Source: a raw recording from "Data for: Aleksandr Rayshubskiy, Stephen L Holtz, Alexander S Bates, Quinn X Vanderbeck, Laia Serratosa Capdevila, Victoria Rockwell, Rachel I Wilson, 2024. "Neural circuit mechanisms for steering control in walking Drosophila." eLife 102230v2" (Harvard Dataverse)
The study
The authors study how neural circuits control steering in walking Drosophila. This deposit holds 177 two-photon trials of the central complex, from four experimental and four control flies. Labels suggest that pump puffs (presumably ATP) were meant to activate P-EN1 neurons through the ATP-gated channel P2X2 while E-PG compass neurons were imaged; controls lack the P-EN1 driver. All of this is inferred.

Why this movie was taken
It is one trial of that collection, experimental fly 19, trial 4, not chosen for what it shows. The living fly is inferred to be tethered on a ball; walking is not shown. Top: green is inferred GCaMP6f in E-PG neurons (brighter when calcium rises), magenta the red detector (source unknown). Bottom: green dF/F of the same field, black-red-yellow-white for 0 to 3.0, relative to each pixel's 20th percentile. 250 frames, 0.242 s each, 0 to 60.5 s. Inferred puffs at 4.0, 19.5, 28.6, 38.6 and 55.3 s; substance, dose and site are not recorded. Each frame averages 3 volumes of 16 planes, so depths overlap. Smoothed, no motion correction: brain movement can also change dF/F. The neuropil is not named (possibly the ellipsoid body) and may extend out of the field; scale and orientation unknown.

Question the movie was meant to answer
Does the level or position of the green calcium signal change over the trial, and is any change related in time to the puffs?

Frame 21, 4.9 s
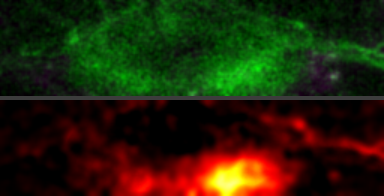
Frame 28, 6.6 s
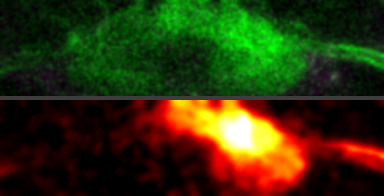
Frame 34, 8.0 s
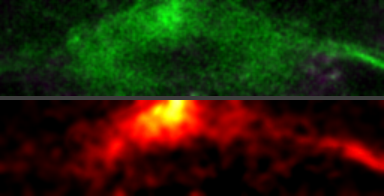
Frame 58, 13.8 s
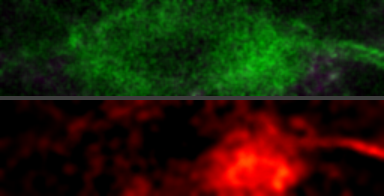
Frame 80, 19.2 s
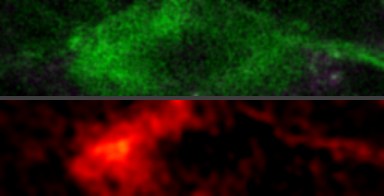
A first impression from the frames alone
Puffs are followed by a common E-PG endpoint rather than an obvious fixed shift. After all five inferred puffs (4.0, 19.5, 28.6, 38.6, 55.3 s) the E-PG bump comes to dominate the process-side lower arc within about 0.5-1.3 s. The fifth bump started nearer the apex (55.2 s) and was moving the other way, yet ended in the same place (56.4 s). In other work, P-EN cells shift the bump by an offset from its current position, so a uniform push should keep differences in starting position. A common endpoint could mean that ATP reaches only some P-EN1 cells, that those wedges are favoured, or that the fly turns to a preferred heading. Spontaneous arrivals at 13.8 and 45.7 s limit the claim, and four of the five starts were similar.

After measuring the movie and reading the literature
Each puff sends the compass to one place
After 13 of 13 chemical puffs in three recordings from two flies, the fly's internal compass signal moved to roughly the same part of its ring within each recording, something the study's authors already report and used to time their puffs.

The compass neurons of the fly carry one bump of activity on a ring, and P-EN1 neurons move it when the fly turns. The first reader saw the bump appear on the same lower arc after every puff and asked whether this is a reset rather than a fixed push.

What cannot be decided here comes first. No movie shows walking, the ATP cloud or a moved pipette, so the cause is untested. The main movie alone cannot separate reset from fixed shift, since its starts are alike (R 0.95 against 0.88, P 0.55). The cropped lower ring compresses angles, so endpoint spreads are underestimates.

The observation itself holds: 5 of 5 puffs in the main movie were followed by new entry to a common region, first reached about 0.4-0.9 s after the puff. It was occupied 55% of the time in the 2 s after puffs and 5% otherwise. Puff 5 reversed the bump; puff 4 only hastened a drift already under way. Without dF/F division the endpoint is looser, with puff 3 an outlier. Cropping, depth overlap and averaging of three volumes can blur the path and narrow the angle, but could not create a puff-timed movement across the field.

Elsewhere, fly 19 trial 21 and fly 17 trial 22 each gave 4 of 4, making 13 of 13 puffs in three movies from two flies, against 4 of 18 in two controls, no better than shifted times. Fly 23 gave 0 of 4 by this measure; a bottom-edge window chosen afterwards lit at 4 of 4. The one test that favours reset over shift is fly 17, where one bump from the far flank and three from near the apex moved in opposite directions to a similar place. One puff carries that contrast.

The likeliest cause, by inference, is that a fixed pipette excites the same local P-EN1 cells each time. A turn to a preferred heading fits less well, since the authors report compensatory turns usually 1.0-1.5 s after the jump, but cannot be excluded without walking data.

The source paper already reports the finding. Its Methods say that within an experiment the bump tended to jump to the same location in every trial, with the pipette generally near glomerulus 4, and that puffs were timed by hand for large jumps, which probably explains the similar starts. My addition is a small check from two sides in one fly. Papers by Green and colleagues could not be opened under the ids tried. The finding is sound but not new.

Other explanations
1. Fixed shift. For: fly 19 shift R 0.90 against endpoint R 0.92 (9 puffs). Against: opposite directions in fly 17, resting on 1 puff of 4. About 0.08.
2. Turn to a preferred heading. For: unpuffed visits to the same arc; walking unseen, so untested. Against: in the main movie, arrival within 0.9 s with a brighter peak, and old and new peaks sometimes coexist (frames 19, 122-123), though a bump crossing the cropped bottom would also look double. Authors place compensatory turns usually 1.0-1.5 s after the jump. About 0.06.
3. Favoured wedges or dF/F baseline. For: control 01 revisits about 140-150 deg unaided. Against: not puff-locked; endpoint persists without dF/F division. As sole cause about 0.04.
4. Experimenter timing. Authors timed puffs by hand for large jumps; probably explains the similar starts, not puff 5's reversal.
5. Motion, crop or puff artefact. Crop narrows spreads but cannot make the bump move; motion is a few pixels in the main movie (not measured in the others); puffed controls show no locked jump. About 0.02.

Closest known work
Nearest: PMC12279373 (opened), the source paper: same deposit and puffs; states the common endpoint within an experiment and uses it. Left over as new: only the numbers, chiefly convergence from two sides in fly 17 (4 puffs, 1 from the far side).
Green et al. 2019, cited there for the procedure and for PEN1-evoked jumps; the id I tried, PMC7688015, was not in the open collection, so not read. That Green et al. 2017 related endpoint to the stimulated glomerulus is a recollection, a lead only; the id tried, PMC6320684, was unavailable.
PMC5440168 (opened, word search): P-EN activation drives E-PG calcium; no focal ATP reset in the passages returned.
PMC5306390 (opened, word search): model in which local input makes the bump jump or slide to the input position; input upstream of E-PG, no experiment.
PMC10881397 (opened, word search): ATP/P2X2 in the bridge on PFL2 cells; different question. PMC10881393 (opened, word search): no matching stimulation found.

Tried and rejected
Motion artefact in the main movie, repeated frames in the main movie and display saturation (at most 8% of ring pixels at white after a puff): rejected. Crop: simulated; narrows spreads, so the 5 deg figure is not a true spread. dF/F division: removed; endpoint stays but is looser in the main movie. Chance: circular shifts of the puff train match endpoint R at 1.6% (main), 6% (fly 19 trial 21, not conventionally significant) and 1.2% (fly 17); leave-one-out new entry 3.6%, 1.6%, 2.8%. These shifts overlap, so they are not many independent samples, and no correction was made for several tests. Fly 23: angular endpoint fails (surrogate 0.38; 0/4 new entries, peak gain -0.05); the bottom-centre window rose at 4/4 puffs (surrogate 1%) but was chosen after seeing the data. Not run: no-puff trials (limit of five opened), walking, pipette position.

